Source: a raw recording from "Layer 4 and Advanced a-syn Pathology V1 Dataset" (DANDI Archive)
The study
Alpha-synuclein preformed fibrils, which seed Lewy-like aggregates, were injected into mouse primary visual cortex (V1), and neuronal calcium was imaged there in vivo months later. The collection was made to follow activity in layer 4 and at an advanced stage of pathology; this mouse belongs to the advanced-stage set.

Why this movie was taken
It is one of many routine runs, not chosen for its content. It shows live Thy1-jRGECO1a mouse 1161, 13 months after injection, in a spontaneous activity run. The file does not say whether this mouse got fibrils or was a control. Two-photon imaging of jRGECO1a, a red calcium indicator in excitatory neurons that brightens when they fire; it does not label aggregates. Left: fluorescence, fixed contrast. Right: rise above baseline (dF/F against each pixel's 30th percentile in this clip), black 0% to white +17%; fine speckle is noise and embossed edges are tissue motion. Raw rate 10 frames/s, 4 averaged per frame; 150 frames, 0 to 59.6 s, an excerpt of a longer run. Frames were rigidly aligned and smoothed in time and space, so brief or weak events may be blurred. Scale and depth not given; the picture may be rotated or mirrored.

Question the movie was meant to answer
What spontaneous calcium activity, if any, occurs in this field, where and when?

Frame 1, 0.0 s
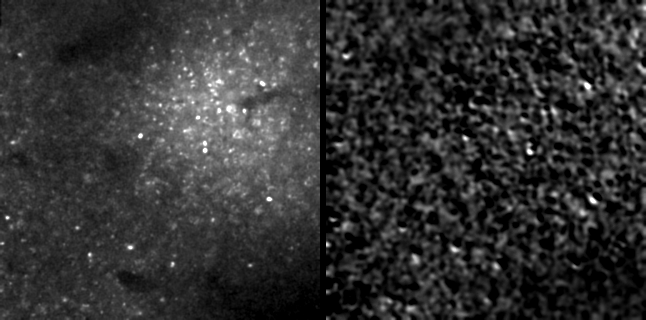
Excitatory neurons of the mouse visual cortex, with their dendrites and axons, fill this field, and jRGECO1a inside them brightens when spikes open voltage-gated channels and calcium enters. In healthy V1, spontaneous firing is usually sparse, with single cells or small groups lighting up for about a second, and the surrounding neuropil sometimes rising together as cortical state changes. The run asks how much of that activity remains 13 months after injection, in cortex that may or may not carry seeded alpha-synuclein aggregates; the indicator cannot show them.

At the start, the tissue appears quiet. Indicator-bearing neuropil gives a diffuse glow, strongest in one patch, and blood vessels probably cast the dark elongated gaps. Few cell bodies stand out. Instead, many compact puncta, smaller than expected for somata, shine steadily; they are probably indicator held in lysosomes, which is known for jRGECO1a and for these Thy1 mice (PMC4846379, PMC6181368), or lipofuscin in an ageing brain, rather than firing cells. In dF/F no soma-shaped rise emerges; the field sits an even 2-3% above its quiet level, too little and too uniform to call a neuropil burst. The few bright spots, including those in the close-up, mostly sit on puncta and have a dark edge on one side, which points to slight tissue displacement rather than calcium entry. One frame cannot establish silence, since weak or brief firing could be hidden.

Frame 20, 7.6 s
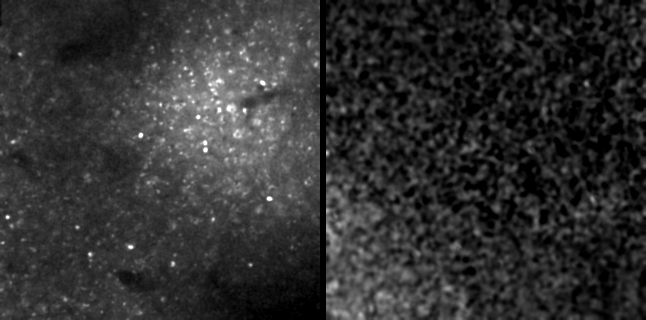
Neuropil in the dim corner of the field, on the far side of the oval gap from the bright patch, is probably becoming active in repeated waves. Its dF/F rises diffusely by 0.8-1.2 s, dips, returns at 2.4-2.8 s, and peaks at 3.6 s at about 7%, and 12% at the extreme corner. That wave also reaches weakly along the dim side and the edge beyond the bright patch. The corner subsides by 4.4 s and climbs again to about 6% at 7.6 s, while the bright patch stays within 1-2% of baseline. A graded rise without cell outlines suggests calcium entering many intermingled dendrites and axons together, as local synaptic drive fluctuates. Its limited extent argues against a whole-field brightness change, though a slight focal tilt or out-of-focus light could contribute.

Cell-sized events are scarce. A compact glow at the extreme corner grows and shrinks with the 3.6 s wave, so it may be local dendrites or a cell taking part. A small isolated glow mid-field, about 5% above its surroundings, builds over roughly 2 s to 5.2 s and fades by 6.8 s, slower than a single brief burst; it remains a candidate only. The edged spots on puncta weaken as the tissue settles, supporting the displacement reading.

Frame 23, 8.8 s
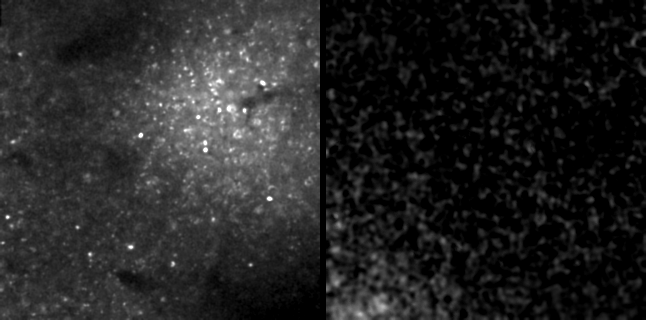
The active neuropil in the dim corner is quieting across most of its extent, with a small focus at the extreme corner holding on longest. At 8.0 s the diffuse dF/F rise still covers much of that corner and weakly reaches toward mid-field. By 8.4 s it has pulled back toward the edge, where the signal holds at about 8%, and by 8.8 s it is largely confined there and weaker, at about 6%, with the brightest clumps at its outer margin. Intermingled dendrites and axons are probably losing shared synaptic drive and clearing calcium. In Thy1-jRGECO1a mice the signal of V1 cells halves in only 110-180 ms (PMC6181368), so a fall stretched over about a second probably follows waning input rather than the indicator's own decay. The remaining focus could be continued local input or a few firing cells, but no soma outline resolves.

Neuropil elsewhere darkens too by 8.8 s, by 1-2%. That weakens my earlier argument against a whole-field component: a common activity decline or a slight focal shift could contribute, though neither alone easily explains a corner that stays bright as the rest falls. The steady puncta show no matching transients.

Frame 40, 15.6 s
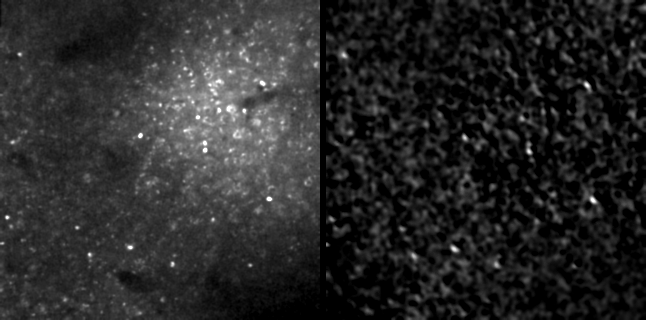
The active neuropil in the dim corner has largely fallen quiet, as its dendrites and axons probably lose shared drive and clear calcium. Its focus shrinks to an edge remnant by 10.0 s. A weaker diffuse rise spreads along that side at 13.2 s, contracts to the corner at 14.4 s and is gone by 15.6 s. This recurrence within seconds would fit fluctuating cortical drive. However, the 13.2 s rise also reaches the very dim opposite corner while tissue motion is evident, so a slight focal shift could explain part of it.

The sharp dF/F spots are not convincing neuronal firing. They appear together on widely separated steady puncta by 11.2 s, almost vanish at 14.4 s and return together at 15.6 s, which points to tissue displacement, perhaps as the animal moves. One softer, isolated glow near a punctum at 10.0 s fades by 11.2 s and could be a brief cellular transient, but no soma outline resolves.

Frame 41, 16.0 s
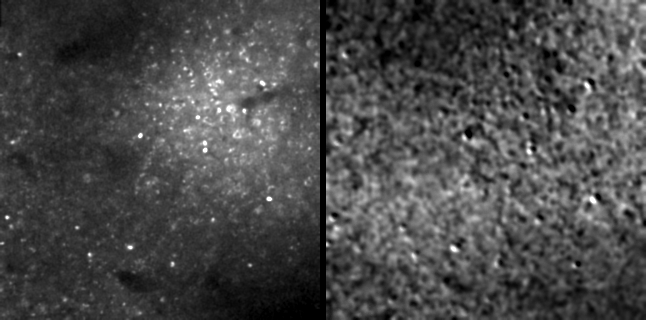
Neuropil across most of the field has probably become active together. Its dF/F goes from near baseline to a diffuse rise of 4-8%, strongest through mid-field beside the bright patch and about half as strong around the elongated vessel shadow. Because neighbouring frames are blended, the true onset is sharper than this view suggests. Unlike the earlier corner-limited rises, this one is field-wide and graded, with no soma outlines, as expected if many intermingled dendrites and axons take in calcium during a shared burst of synaptic drive.

The tissue is displaced as well. Steady puncta, including those in the patch, pair a bright edge with a dark one on the same side, but this offset arrived by about 15.2 s and has since barely changed, and the puncta keep the same brightness. The displacement therefore precedes the rise by nearly a second and does not grow with it. In other mice, arousal first depolarises V1 (PMC5883328), so the animal may have stirred and the cortex responded. A focal shift could also raise fluorescence without calcium, but it should change the puncta too.

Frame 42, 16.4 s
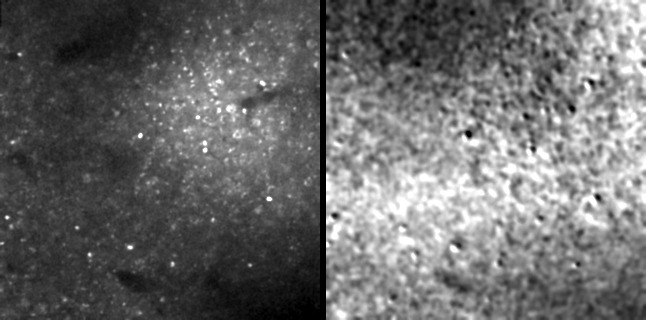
Neuropil calcium probably reaches its highest level of the run so far, as a burst of cortical drive recruits intermingled dendrites and axons across the field. The dF/F rise averages about 11%. It reaches about 15% in a broad mid-field band that extends toward the dim side, is also strong along the edge beyond the bright patch, and is weaker within the patch, at about 10%. Tissue around the elongated vessel shadow rises too, but only by 6-7%, and the oval gap lags its surroundings. Along any one scanned strip the added light scales with how much labelled tissue lies there, which argues against stray light.

The paired edges on the steady puncta keep nearly the same direction and strength, and the puncta neither brighten nor dim by more than about 1%. A change in illumination should have brightened them with the neuropil, and a focal shift large enough to matter should have dimmed or softened them. This favours a shared calcium transient in the diffuse neuropil, which lysosome-trapped indicator would hardly report. Out-of-focus neuropil may contribute. No firing cell body separates from the diffuse signal, so the contribution of local somata remains unknown.

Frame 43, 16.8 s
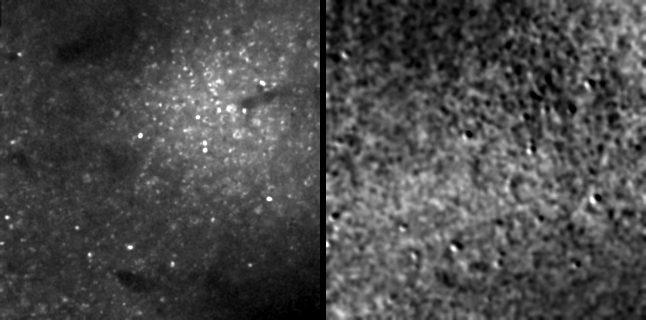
The neuropil's shared activation has passed its peak and is already subsiding, probably because the burst of synaptic drive has ended and dendrites and axons are clearing calcium. The dF/F rise falls by roughly half almost everywhere, bright patch included, where about 5% remains. It lasts longest at the extreme dim corner, where the earlier focus sat, and in the mid-field band. The level now nearly equals that at 16.0 s. Since each view blends in its neighbours, this symmetry means the burst itself was confined to a few tenths of a second around 16.4 s, with a sharper and larger peak than the blended views show.

The paired edges on the steady puncta keep their direction and strength, and the puncta keep their brightness, as the glow fades. Sideways shift therefore does not set the glow's level, and a focal excursion that left the puncta untouched would be surprising. A quick fall suits this indicator: in Thy1-jRGECO1a mice the signal of V1 cells halves in 110-180 ms (PMC6181368). A faint crescent around a rounded, possibly somatic profile persists through the fall, suggesting displacement rather than firing. No active cell body emerges.

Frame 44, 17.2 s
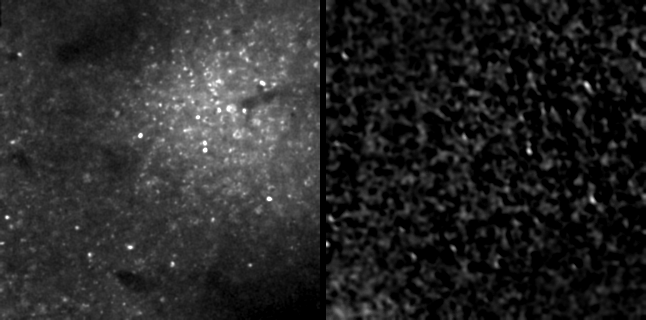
The neuropil's shared rise is over: within 0.8 s of its peak, dF/F has fallen from about 11% to about 1% across nearly the whole field. Only a faint diffuse remnant persists at the extreme dim corner, where the earlier focus sat, so that neuropil may still receive some local drive.

If the rise was calcium, a brief synchronous burst switched off and dendrites and axons cleared it quickly. Such clearance is within reach for these mice: with a half-decay of 110-180 ms reported for Thy1-jRGECO1a cells in V1 (PMC6181368), little signal should remain after 0.8 s. The absence of a longer tail suggests that no sustained activity followed the burst. The tissue has not settled back at the same time: the puncta keep almost the same offset as at 16.4 s, and the same brightness, although the glow has gone. Glow and displacement therefore come apart, which makes focal shift a weak rival, though it is not excluded.

The crescent at the rounded profile is fainter. No soma remains bright to suggest cell firing that outlasted the event.

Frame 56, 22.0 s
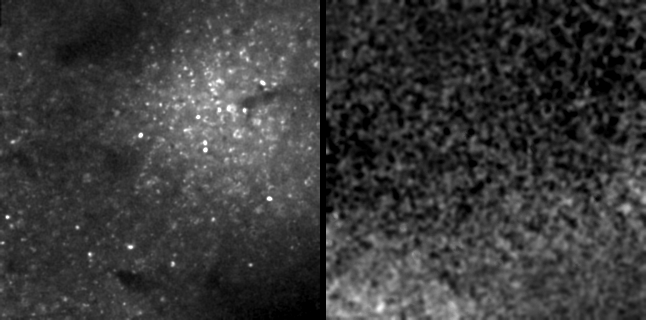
Neuropil in the dim corner has probably become active twice more, the second time over a wider territory. Its dendrites and axons stay near baseline at 18.0 s, rise diffusely to about 6% at 19.6 s, and return to the noise floor by 20.4 s. By 22.0 s a stronger rise of 7-8% fills the corner and runs along that whole side, through the darkest corner to tissue beyond the bright patch, while the patch stays within about 2% of baseline. Recurrent local drive recruiting a variable area would fit this.

The puncta edges are strongest at 18.8 s but nearly absent at 22.0 s, so this rise does not need sideways displacement. The puncta also keep their brightness to within about 2% from 20.8 to 22.0 s, so a focal change is not evident. The distant, equally dim vessel shadow rises only from about 2% to 3%, arguing against a uniform added background. At 21.2 s the rest of the field is faintly raised while the corner is dark, but it does not sink as the corner brightens, so a simple focal see-saw fits poorly. Calcium is the better reading, though still only probable. No soma separates from the neuropil.

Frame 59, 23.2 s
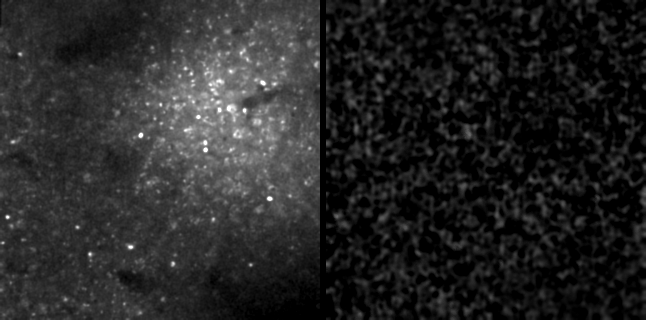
The neuropil along the dim side reaches its peak and then falls quiet, probably as its dendrites and axons lose a shared burst of synaptic drive and clear calcium. From 22.0 to 22.4 s dF/F strengthens to about 10% in the territory already active, most at the extreme dim corner (about 14%) and at the edge beyond the bright patch, while the patch itself changes by little more than 1%. It drops by about half by 22.8 s and is near the noise floor everywhere by 23.2 s.

Puncta edges stay nearly absent and the puncta hold their brightness to within about 2%, so neither sideways displacement nor an obvious focal change explains this rise. The fall is well within the speed of Thy1-jRGECO1a, whose signal halves in 110-180 ms in V1 cells (PMC6181368), and the field ends at its ordinary quiet level rather than below it.

Two compact foci, one at each strong spot, peak with the neuropil, about 7% above their immediate surroundings and without a matching dark edge. The one beyond the patch persists at 22.8 s and is gone by 23.2 s. Both were faintly present at 22.0 s, so local cells or dendrites may have been active then, though no soma outline resolves.

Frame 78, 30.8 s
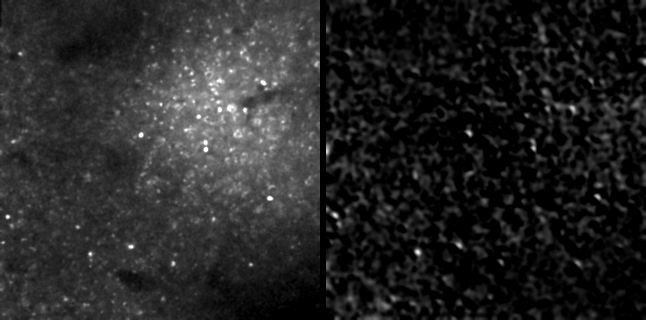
The neuropil falls mostly quiet over these 7.6 s, with no repeat of the two broad bursts, so any shared cortical drive is intermittent and becomes weak. First, dendrites and axons in the dim corner and along the dim side rise once more, to 3-5% at 24.0 s, and fall to the noise floor by 24.8 s. The whole field then sinks to its lowest level so far at 26.4-26.8 s and stays low through 29.2 s. A small rise of about 3%, confined to the dim corner, returns at 30.0-30.4 s and is fading by 30.8 s.

A faint compact focus lingers at the extreme dim corner at 25.6 s, gone by 27.2 s. It glows while the surrounding neuropil is dark, which would suit a local cell or dendrite, but it sits at the edge of the field and is little stronger than the noise there, so it is weak evidence of firing.

From 27.2 s, small bright spots reappear at several scattered, steady puncta and strengthen together by 30.8 s. Such widely separated structures brightening in step again point to slow tissue displacement rather than neuronal firing.

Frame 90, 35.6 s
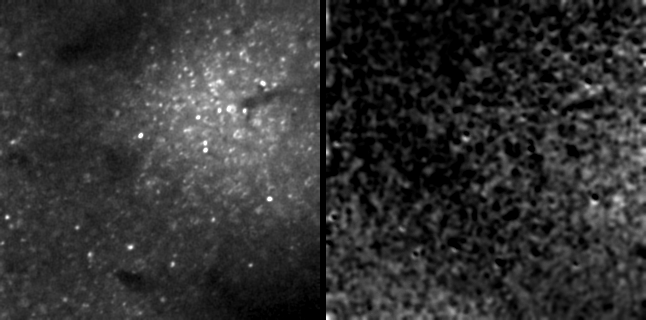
The neuropil ends its quiet spell with two diffuse rises, but the second looks partly like a shift in focal depth rather than calcium alone. Dendrites and axons stay near baseline through 33.2 s. By 34.0 s dF/F lifts along the dim side and the edge beyond the bright patch, largely fades by 34.8 s, then returns more strongly by 35.6 s in the same territory, while tissue around the elongated vessel shadow stays low. Recurrent shared synaptic drive could explain this repeated pattern.

At 35.6 s, however, the edges on the puncta have changed direction, the small vessel-like gap in the patch gains a bright border, and many compact dark holes interrupt the glow. Several steady puncta also look dimmer. Bright structures dimming as their surroundings brighten is what a slightly displaced focal plane would give, so movement, perhaps the animal stirring, probably contributes. A genuine arousal-linked calcium rise could accompany it. No soma fires distinctly.

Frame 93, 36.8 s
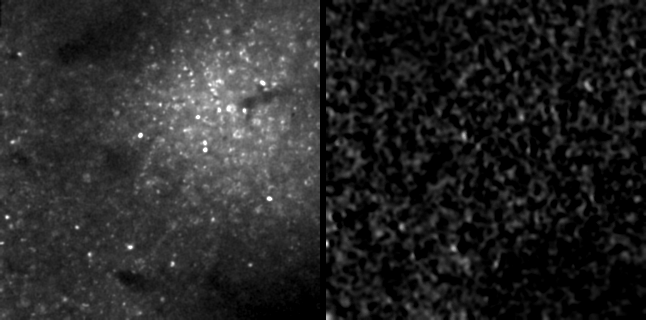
The neuropil's second rise is ending, either because a brief burst of shared drive has stopped and dendrites and axons are clearing calcium, or because the tissue is coming back into sharp view. At 36.0 s the dF/F glow still covers the dim side and the edge beyond the bright patch, at about 3-4%. It falls by 36.4 s, lingering mainly in the dim corner, and is near the noise floor by 36.8 s except at the extreme corner, where a weak focus persists.

The glow outlasts the sideways displacement: the bright border on the patch's vessel-like gap and most puncta edges fade by 36.0 s. By 36.8 s narrow edges reappear on several puncta with no diffuse rise. Sideways offset is therefore a poor explanation. However, fine structure is softest at 36.0 s, when the puncta are about 3% dimmer and one shows a dark centre with a pale rim, and both sharpness and puncta brightness recover together as the glow fades. That parallel keeps defocus or motion blur a strong rival, so calcium is much less secure here than at 16.4 or 22.4 s. A faint ring near the patch at 36.8 s barely exceeds noise and is not convincing somatic firing.

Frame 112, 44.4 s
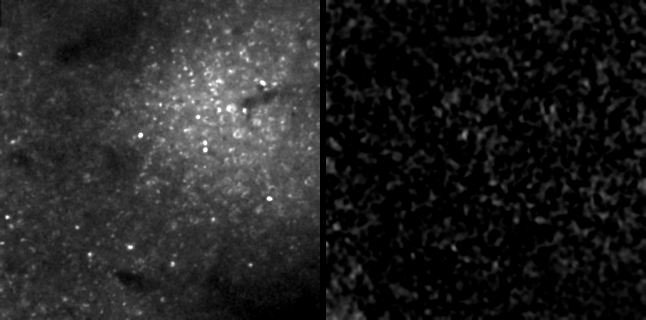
The dim-corner neuropil becomes active once more, then the whole field sinks into a quiet state. By 38.0 s its dendrites and axons show a diffuse dF/F rise of about 5%, strongest at the extreme corner and fading toward the bright patch, and by 38.8 s this has largely gone. The patch and the edge beside it keep a faint 1-2% lift at 39.2 s. The whole field dips at 40.0-40.4 s, a similarly faint lift returns beside the patch at 40.8 s, and by 42.0 s it has faded.

Activity passing between neighbouring territories is possible, and a slow focal tilt could also alternate corner and patch. The puncta stay sharp and equally bright at 38.0 s, which gives tilt little support for the corner rise; the patch lifts are too close to noise to interpret. The extreme corner brightens briefly once more at 42.4 s, by about 3%. At 43.2 s even the speckle thins, so fluorescence lies below baseline almost everywhere, as it did near 26-27 s, meaning little shared drive. By 44.4 s only a weak focus returns at the extreme corner. The spots on puncta mostly fade after 38.0 s, and no cell body fires distinctly.

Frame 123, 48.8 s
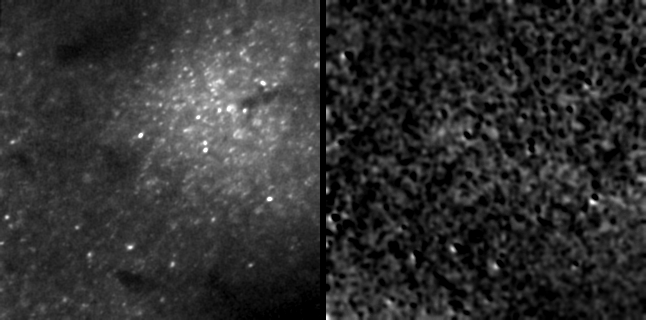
The neuropil stays quiet for most of this interval, then rises almost field-wide by 48.8 s, probably with a bodily movement that also shifts the tissue. Its dendrites and axons show only faint lifts at 45.2 s, mainly on the bright-patch side, and at 46.0 s, more widely; both are near noise and give way to low dF/F at 46.4-48.0 s.

At 48.0 s edges appear on a few puncta while the neuropil is still dark, so displacement is detectable before the glow. By 48.8 s a diffuse dF/F rise of 2-3% spreads nearly evenly over the field, the tissue around the elongated vessel shadow included. An arousal-linked burst of synaptic drive could follow movement in this order.

However, puncta have lost about a tenth of their brightness and look slightly smeared, with dark holes in dF/F. Motion blur or defocus would spread their light into the surrounding neuropil, so calcium is less secure here than at 16.4 s, when the puncta held steady through a much larger rise. No soma fires distinctly.

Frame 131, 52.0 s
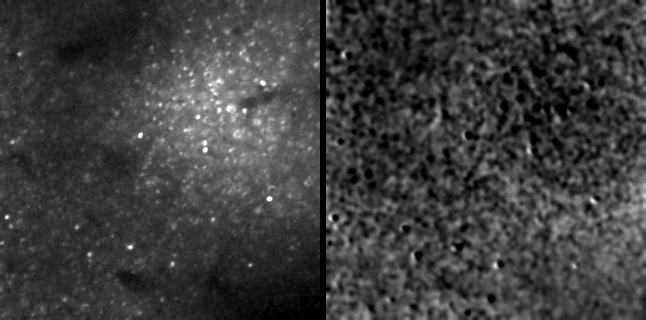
The tissue jolts and settles, and the neuropil stays mildly elevated before the dim side rises further. At 49.2 s steady puncta across the field streak in one shared diagonal direction and lose about a quarter of their contrast, so the brain is moving within the averaged frame, probably as the animal stirs. By 50.0 s they are nearly sharp again, and by 50.4 s fully restored. Smeared light could explain the glow up to then, but a 2-3% rise remains over most of the field through 51.2 s, with the puncta back to normal. That lasting part is better explained by arousal-linked calcium in dendrites and axons, or by a slightly different tissue depth after the jolt.

By 51.6 s the rise is growing along the dim side while the patch dips by about 1%. By 52.0 s it reaches 6-8% across that side and the darkest corner, strongest at the edge beyond the patch and in the adjoining dark corner. Shared synaptic drive, roughly 3 s after the jolt, would fit. However, the tissue is displaced again by 51.6 s and the puncta are slightly softer and about 4% dimmer at 52.0 s, so motion or focus may contribute. No soma fires distinctly.

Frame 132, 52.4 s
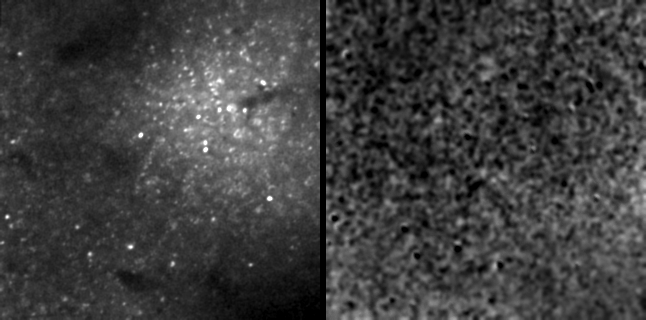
The dim-side neuropil stays active, or at least elevated, while the bright patch recovers. Over 0.4 s the diffuse dF/F rise across the dim side and the edge beyond the patch holds at about 6-8%, slightly patchier. The patch climbs by less than 1%, to about 3%, and the tissue around the elongated vessel shadow keeps its mild 4% elevation. If shared synaptic drive is sustaining calcium entry in dendrites and axons, it has not clearly begun to fade, though blending between neighbouring frames would hide a fall this early.

The edges on several puncta in and beyond the patch weaken because the tissue is sliding back through its usual position, and the puncta remain slightly soft and about 3% dim. The patch's recovery is therefore probably tissue movement rather than neurons there starting to fire. The dim side does not change as this slide proceeds, so sideways position does not set its level, and a see-saw tilt explains this moment poorly. That modestly favours calcium, though one 0.4 s step cannot exclude focal drift. No soma fires distinctly.

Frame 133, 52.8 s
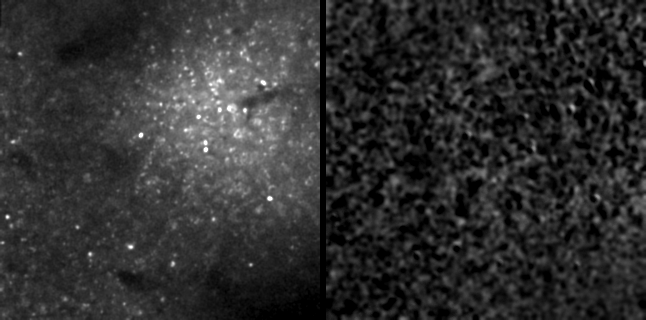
The dim-side neuropil has mostly stopped glowing, probably because a brief bout of shared synaptic drive ended and its dendrites and axons are clearing calcium. The diffuse dF/F rise held through 52.4 s, then drops within 0.4 s from 6-8% to about 2-4%, leaving a weak, patchy remnant along the dim side and the edge beyond the bright patch. A drop of this speed suits the indicator's decay in these mice.

The fall is not confined to the active territory: the patch and the tissue around the elongated vessel shadow, mildly raised since the jolt, also darken by 1-2%. A shared arousal-linked elevation ending across the field would do this, and so would a small change in focus. The puncta neither brighten nor sharpen much as the neuropil dims, so the glow was not simply light spread from blurred puncta, which leaves calcium the somewhat better reading. Edges weaken on some dim-side puncta but sharpen on others in and just beyond the patch, so the tissue is still sliding. No soma stays bright as the neuropil fades, so cell-body firing remains undetected.

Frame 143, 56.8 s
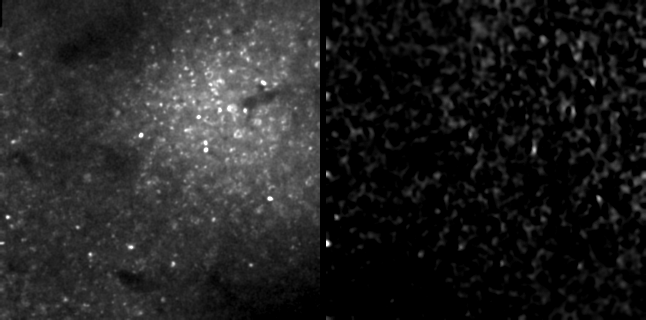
The neuropil is mostly quiet, with no convincing burst of shared activity after the rise at 52.0 s. By 53.6 s the last remnant and the field-wide elevation that followed the jolt have gone, and dendrites and axons in the dim corner and along the dim side have fallen about 3% below baseline while the bright patch stays closer to it. That dip persists at 54.0 s, gives way to a faint 1% lift in the corner at 54.8 s, and is back by 56.8 s.

The baseline here is each place's 30th percentile, so a territory that is often active sits below it whenever it is truly quiet, and this corner sank just as low near 27 and 43 s. The dip therefore more likely means little ongoing local drive than focal tilt, though the tissue is moving too. Edges on scattered steady puncta strengthen from 54.0 s, reverse side by 55.6 s and persist, so the brain swings from one offset to the opposite one. Neuropil does not brighten with this swing, another sign that sideways displacement alone does not produce the diffuse rises. Spots at the field margin also fit shifting tissue rather than firing. No soma fires distinctly.

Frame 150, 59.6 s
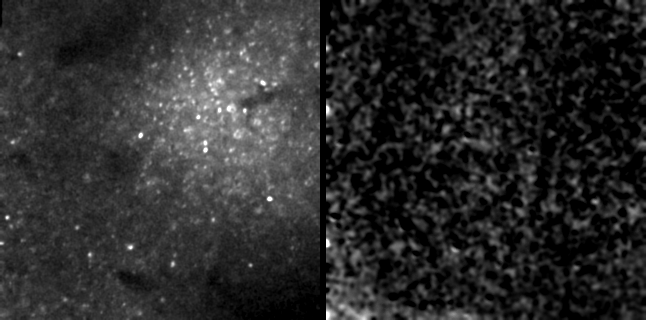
The dim-corner neuropil recovers from its quiet dip and then probably becomes active again at the extreme corner. Its dendrites and axons return to about baseline by 57.6 s and rise to about 3% at 58.0 s. A weak lift of 1-2% spreads over most of the field at 58.0-58.4 s and fades first on the dim side. By 59.2 s a small focus appears at the extreme corner; by 59.6 s it is brighter, about 6%, and spreads along the adjoining margin.

Renewed local synaptic drive could explain this, since the corner has lit up repeatedly. However, the tissue slides back from its offset by 59.6 s, the puncta soften and dim by a few per cent, and the glow hugs the field margin, so movement is a strong rival, and the clip ends before any decay. The rounded glow on a steady punctum beyond the patch at 58.8-59.2 s is more likely displacement or focus than firing.

Over the minute, the activity that can be argued for is intermittent, diffuse neuropil signal, best supported at 16.4 and 22.4 s, when the puncta kept their place and brightness as the neuropil rose. No soma fires convincingly, though weak or brief firing could be hidden, and none of this identifies an alpha-synuclein effect.

